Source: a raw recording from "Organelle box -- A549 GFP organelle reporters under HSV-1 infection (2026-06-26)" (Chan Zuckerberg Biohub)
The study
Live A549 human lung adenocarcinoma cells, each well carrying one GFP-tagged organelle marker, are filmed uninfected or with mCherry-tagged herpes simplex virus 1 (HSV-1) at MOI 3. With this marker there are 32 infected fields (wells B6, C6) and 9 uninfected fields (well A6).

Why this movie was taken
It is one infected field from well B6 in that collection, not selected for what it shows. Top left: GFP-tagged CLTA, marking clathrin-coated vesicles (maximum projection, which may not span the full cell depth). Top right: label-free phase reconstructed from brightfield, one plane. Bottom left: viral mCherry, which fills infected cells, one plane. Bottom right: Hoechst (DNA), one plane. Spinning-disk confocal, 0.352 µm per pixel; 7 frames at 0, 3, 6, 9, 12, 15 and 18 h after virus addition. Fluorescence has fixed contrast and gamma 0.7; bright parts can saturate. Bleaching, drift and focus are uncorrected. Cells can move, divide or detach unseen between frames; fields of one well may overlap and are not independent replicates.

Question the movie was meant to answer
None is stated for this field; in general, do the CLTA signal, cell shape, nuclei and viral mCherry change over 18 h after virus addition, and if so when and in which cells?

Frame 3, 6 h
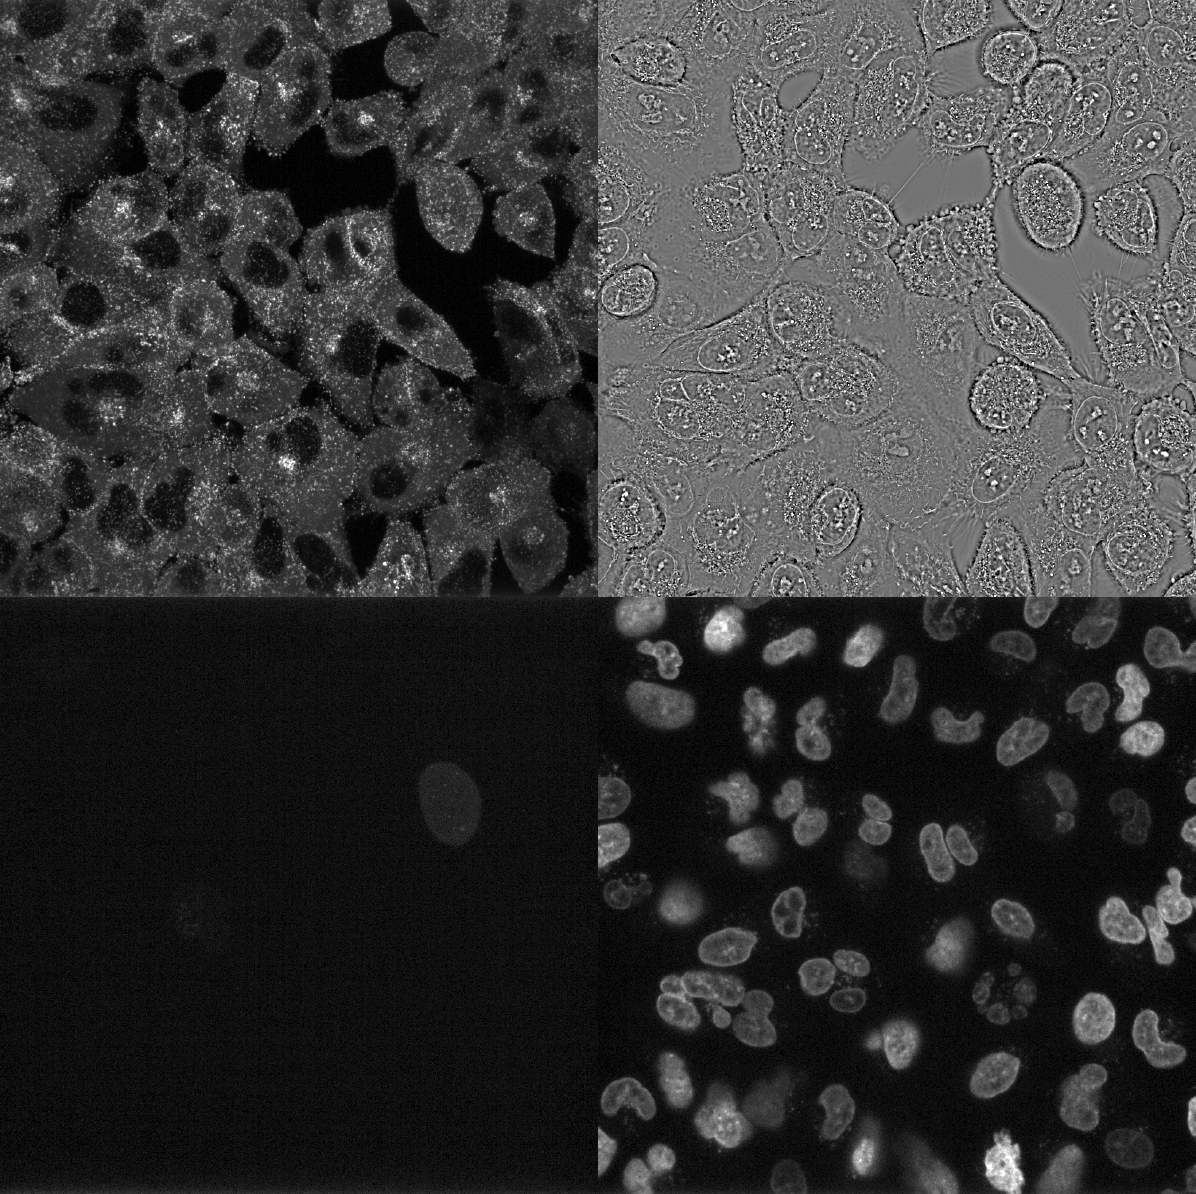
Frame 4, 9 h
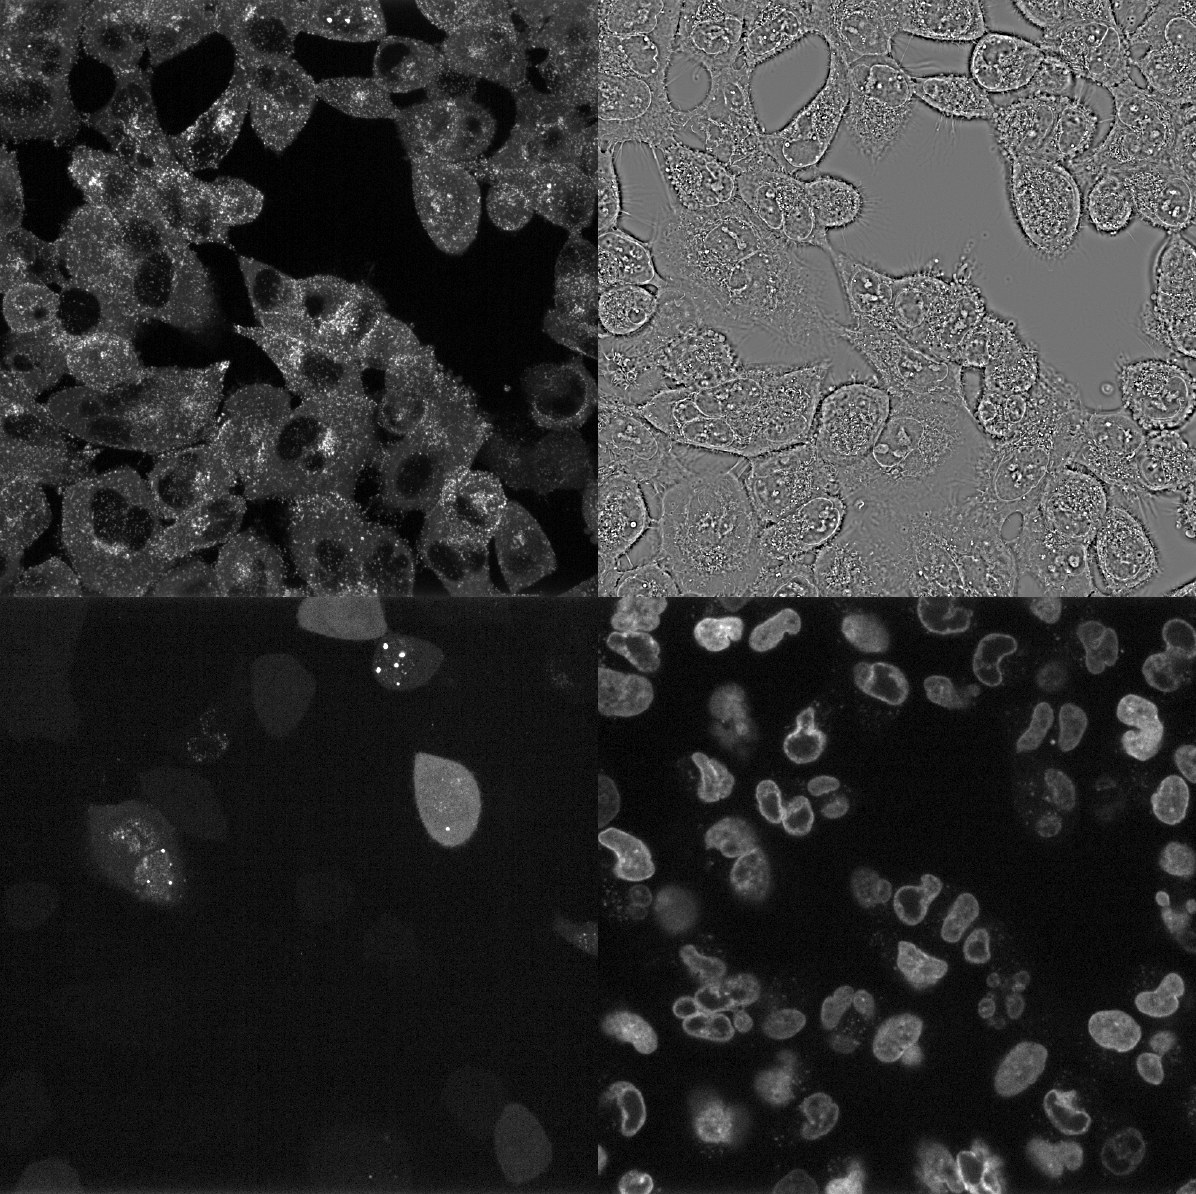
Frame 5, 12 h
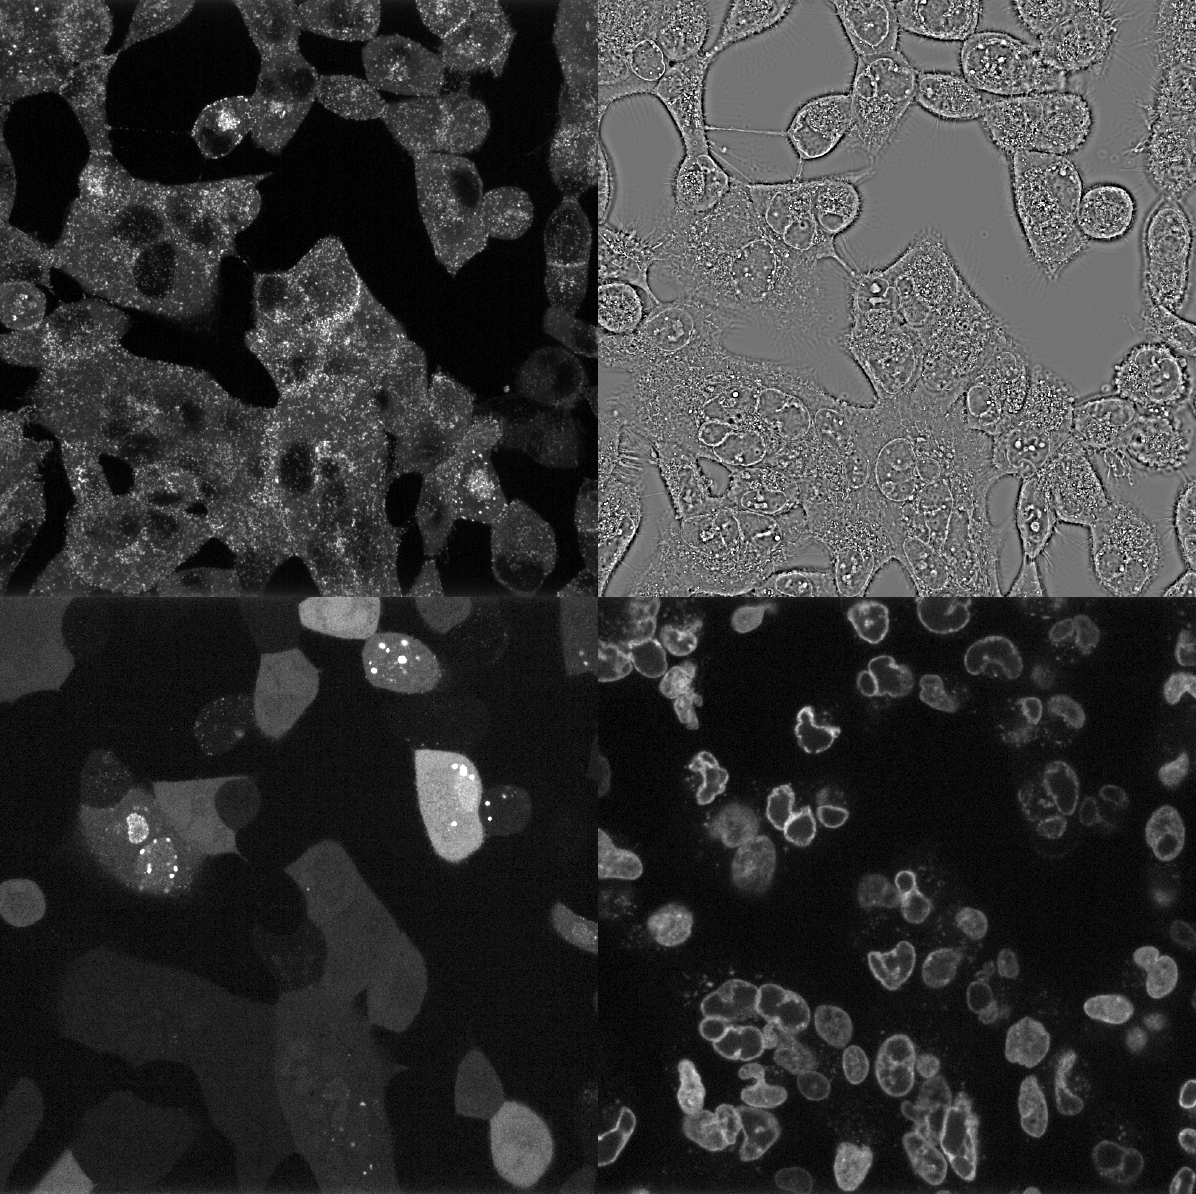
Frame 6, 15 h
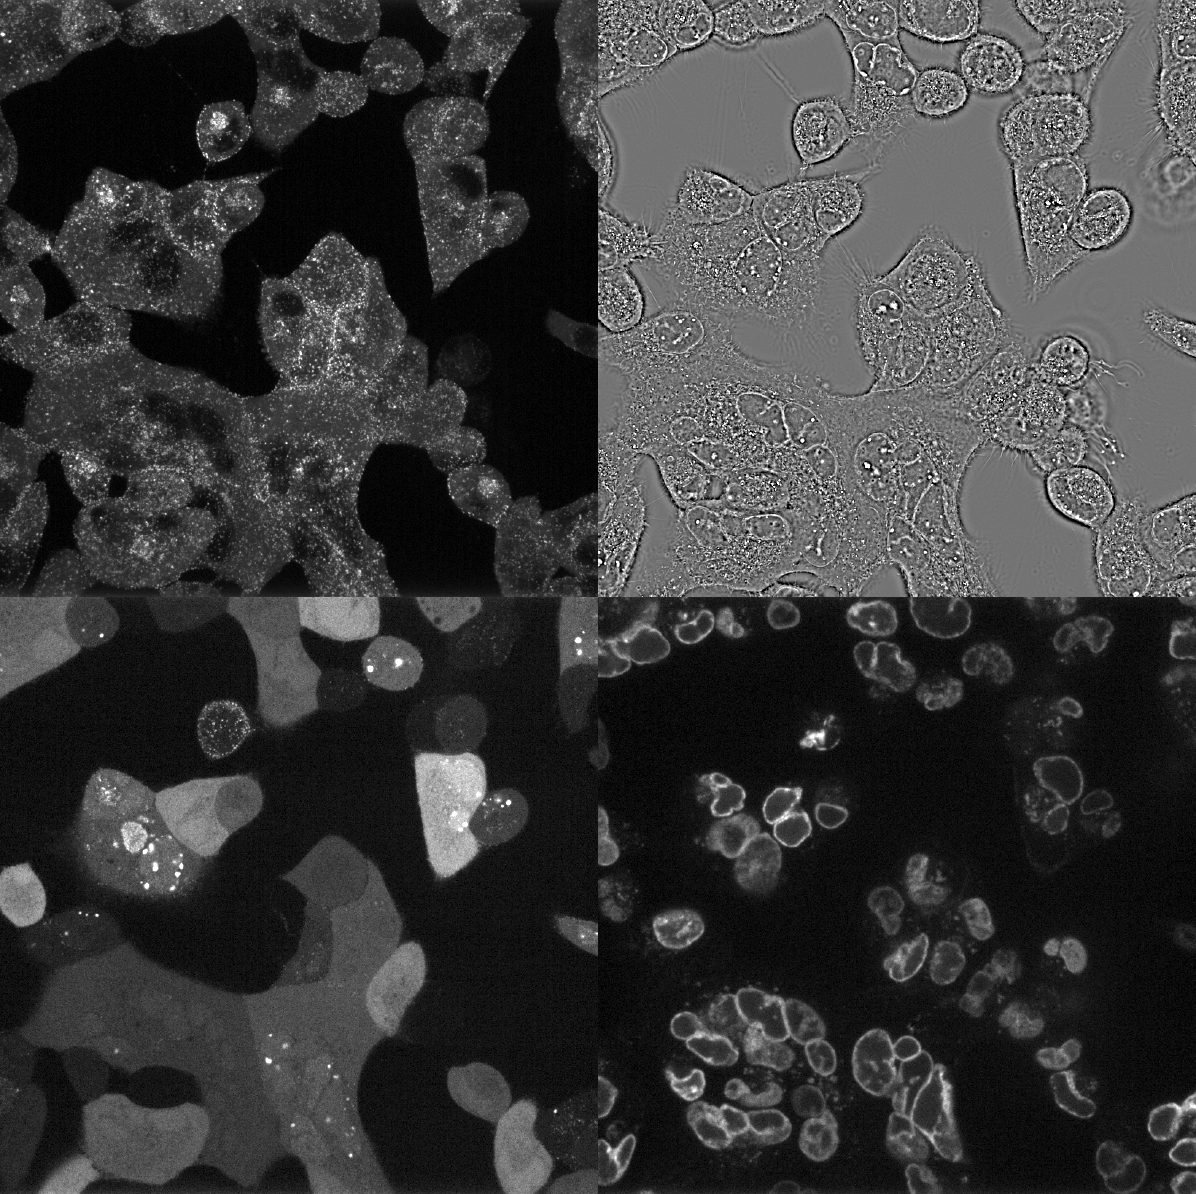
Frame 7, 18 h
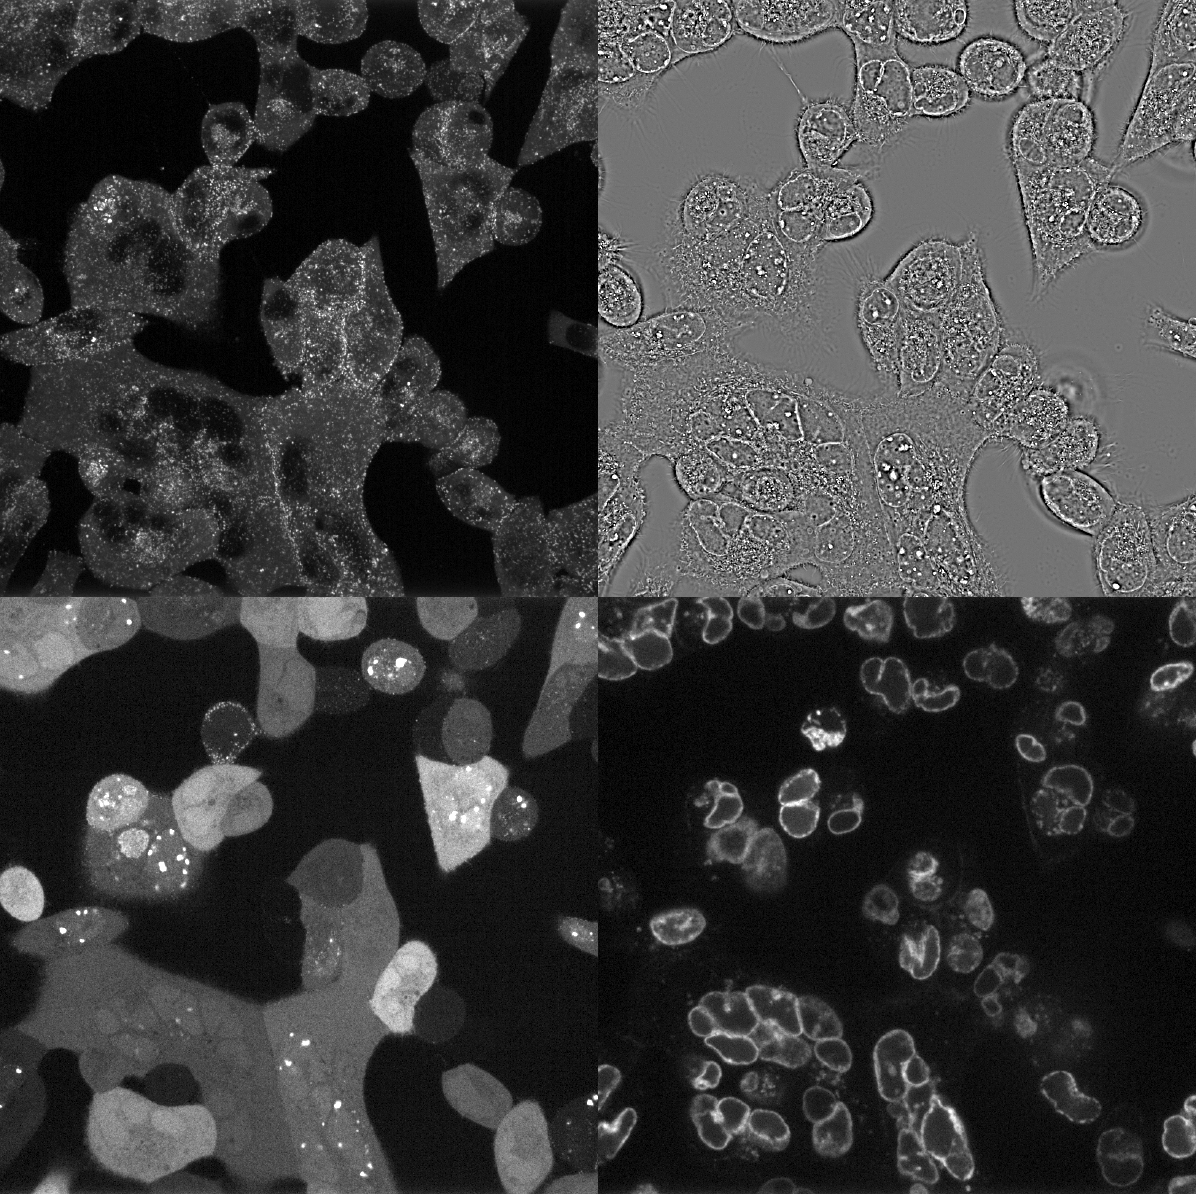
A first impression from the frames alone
Two probable syncytia share a stable border that stays sharp in mCherry and carries CLTA puncta. Seen: two broad territories with crowded rimmed nuclei and few internal cell borders meet at an abrupt mCherry step that stays in place for 6 h. The earlier notes put the step at about 1.8-fold falling to 1.3-fold. CLTA puncta line the border at the later times. Known: HSV-1 glycoproteins can fuse neighbouring cells. Inference: fusion proceeded inside each territory but stopped at this interface, so something local may block fusion, such as too little receptor or gB/gD, or clathrin-driven retrieval of glycoproteins. The shrinking ratio may mean a slow leak through small pores, or only that the dimmer side is catching up in expression.

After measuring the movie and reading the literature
Two probable herpes giant cells touch without merging
In one movie, two large many-nucleated patches of herpes-infected lung cells lie side by side in three pictures spanning six hours while the red viral marker stays at different levels on the two sides, so they probably had not merged; many other touching infected cells in these movies also stay distinct, and the cause was not tested.

Missing tests come first. There is no membrane stain, bleaching, z-stack, glycoprotein or receptor image, so cytoplasmic separation, a fusion block and any role of clathrin are untested. The case is one border in one movie, over three frames.

The border is real. With display gamma undone, mCherry differs 2.06-, 1.75- and 1.49-fold at 12, 15 and 18 h. The edge is about 2 µm wide at 12 and 18 h, wider at 15 h, and moves up to 9 µm. By eye the left side holds about 9 nuclear profiles and the right 6-8; automatic counts were lower.

Two syncytia that had not broadly merged is the best reading (about 72%). At 9 h the area held separate cells; by 12 h mCherry is even inside each territory. Fusion between those times is inferred. It is not proven, because elsewhere neighbours became equally bright with an outline still visible. The upper right lobe also keeps a CLTA contour despite equal mCherry.

The ratio falls without evidence of a leak: the difference is 77 then 81, and both sides gain equally. Of 38 other and same contacts tracked with a kept step, 23 ratios also fell.

CLTA at the border is clear at 18 h. It ranks 2nd, 1st and 1st of 121 shifted curves, and is enriched 3.2- then 5.1-fold. But a second line filter finds it unremarkable at 12 and 15 h, and it ranks only 10th of 79 and 6th of 113 contacts. The filter also separates infected from uninfected fields poorly. A retrieval mechanism is unsupported.

Is non-merging usual? My earlier per-frame counts were biased, because equal neighbours are joined by the method. Tracking 72 unequal contacts in four fields from 15 to 18 h gave 38 kept, 1 at 1.29, 16 in one region and 17 lost. By eye about 4 of the 16 could be real fusion. So persistent steps are common, but general refractoriness is not shown and chance explains this border as well. A pair with at least 4 detected nuclei on each side at both times was found only here.

Imaging artefacts: CLTA is a maximum projection, so steep apposed membranes could create the line. mCherry is one plane, so overlap or thickness could add to the step; GFP was 1.26-fold higher on the brighter side at 18 h but 0.87 at 12 h. Three-hour sampling could hide brief events.

The record has no paper. The nearest opened work says HSV-1 cell fusion is rare and regulated. Only this live example is left as new. Bleaching across the border and frequent imaging would decide.

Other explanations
1. Clathrin-driven glycoprotein retrieval blocks fusion at this border (about 4%). For: CLTA enrichment. Against: other contacts equal or exceed it; the line stands out clearly in a second test only at 18 h, after the step was already present at 12 h. No glycoprotein imaged.
2. Infected cells in general become refractory to fusion (cause beneath the best explanation; cannot tell, about 25%). For: 38 of 72 steps kept. Against or unresolved: 16 pairs became one region by 18 h. By eye about 7 of these are tracking errors, about 5 are catch-up with an outline still visible, and about 4 (a check panels 3, 9, 14, 15) could be real fusion after 15 h; 17 contacts were lost.
3. Chance: fusion is rare per contact and this one had not occurred (about 50% as underlying cause). Not separable from 2 with 3 h frames.
4. Overlap or thickness difference makes the step (about 9%). For: single plane, wider edge at 15 h, GFP higher on the bright side at 15 and 18 h (1.12, 1.26). Against: 2 µm edge at 12 and 18 h, separate nuclear groups, GFP 0.87 at 12 h.
5. Territories are not syncytia but similarly expressing or polyploid cells (about 12%). For: equal mCherry can arise without visible fusion; a CLTA contour separates the upper right lobe from the sheet below although mCherry is equal (234 against 245-257). Against: even mCherry over about 100 µm, separate cells at 9 h, nuclear groups.
6. Slow leak through small pores (about 5%). Against: no left gradient, no fall in the difference. The right-side slope (-0.49, -0.69) falls away from the border, opposite to depletion at the border.

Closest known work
Nearest opened: PMC5962101 (passages). HSV-1 with syncytial mutations or salubrinal makes syncytia; it states cell fusion rarely occurs in HSV-1 infections and that additional viral proteins regulate the core fusion complex. Same: incomplete, regulated fusion. Differs: Vero cells, fixed ZO-1/nuclei scoring, no border between two syncytia in the passages read. Left as new: only the live picture of one such border with mCherry and CLTA.
PMC8472851, the HSV-1 membrane fusion review (opened, passages): gK both restrains and supports virus-induced fusion; no border imaging in the passages read.
PMC12499918 (opened, passages): syncytial variants in Vero; superinfection exclusion is somewhat independent of syncytium formation. About entry, not contacts between syncytia.
PMC13556964 (opened, passages): review of syncytium-forming HSV-1. Its list cites Avitabile 2004 (not opened; title only): UL20p/gK inhibits fusion even with endocytosis-defective gB, a lead against a need for endocytosis.
PMC9241892 (not opened; abstract only): gD-independent superinfection exclusion. Related only.

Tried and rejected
A 12 h background patch inside a cell gave negative values; replaced by GFP-defined background. A per-row edge search was thrown off by puncta and gaps. The first contact table counted nuclei as regions; filtered in a check.
Per-frame contact counts (72 of 79 and 105 of 113 at ratio 1.3 or more) are biased: the segmentation joins neighbours differing by less than about 1.15-fold, so fused or equal cells cannot be counted. I no longer use them as evidence that nearly all contacts stay unfused. Tracking gives the weaker 38 of 72; of the 16 same-region cases, inspection could not exclude fusion in about 4.
Ratio drift: among the 38 kept contacts, 23 fell and 15 did not, so a falling ratio is common and not diagnostic.
Uninfected CLTA: the line filter's upper percentiles are similar in A_6_6 and infected fields (99th at 18 h: 1.82 against 1.66-2.07), so it shows no infection-specific CLTA line. My by-eye impression of sparser lines in uninfected cells is dropped.

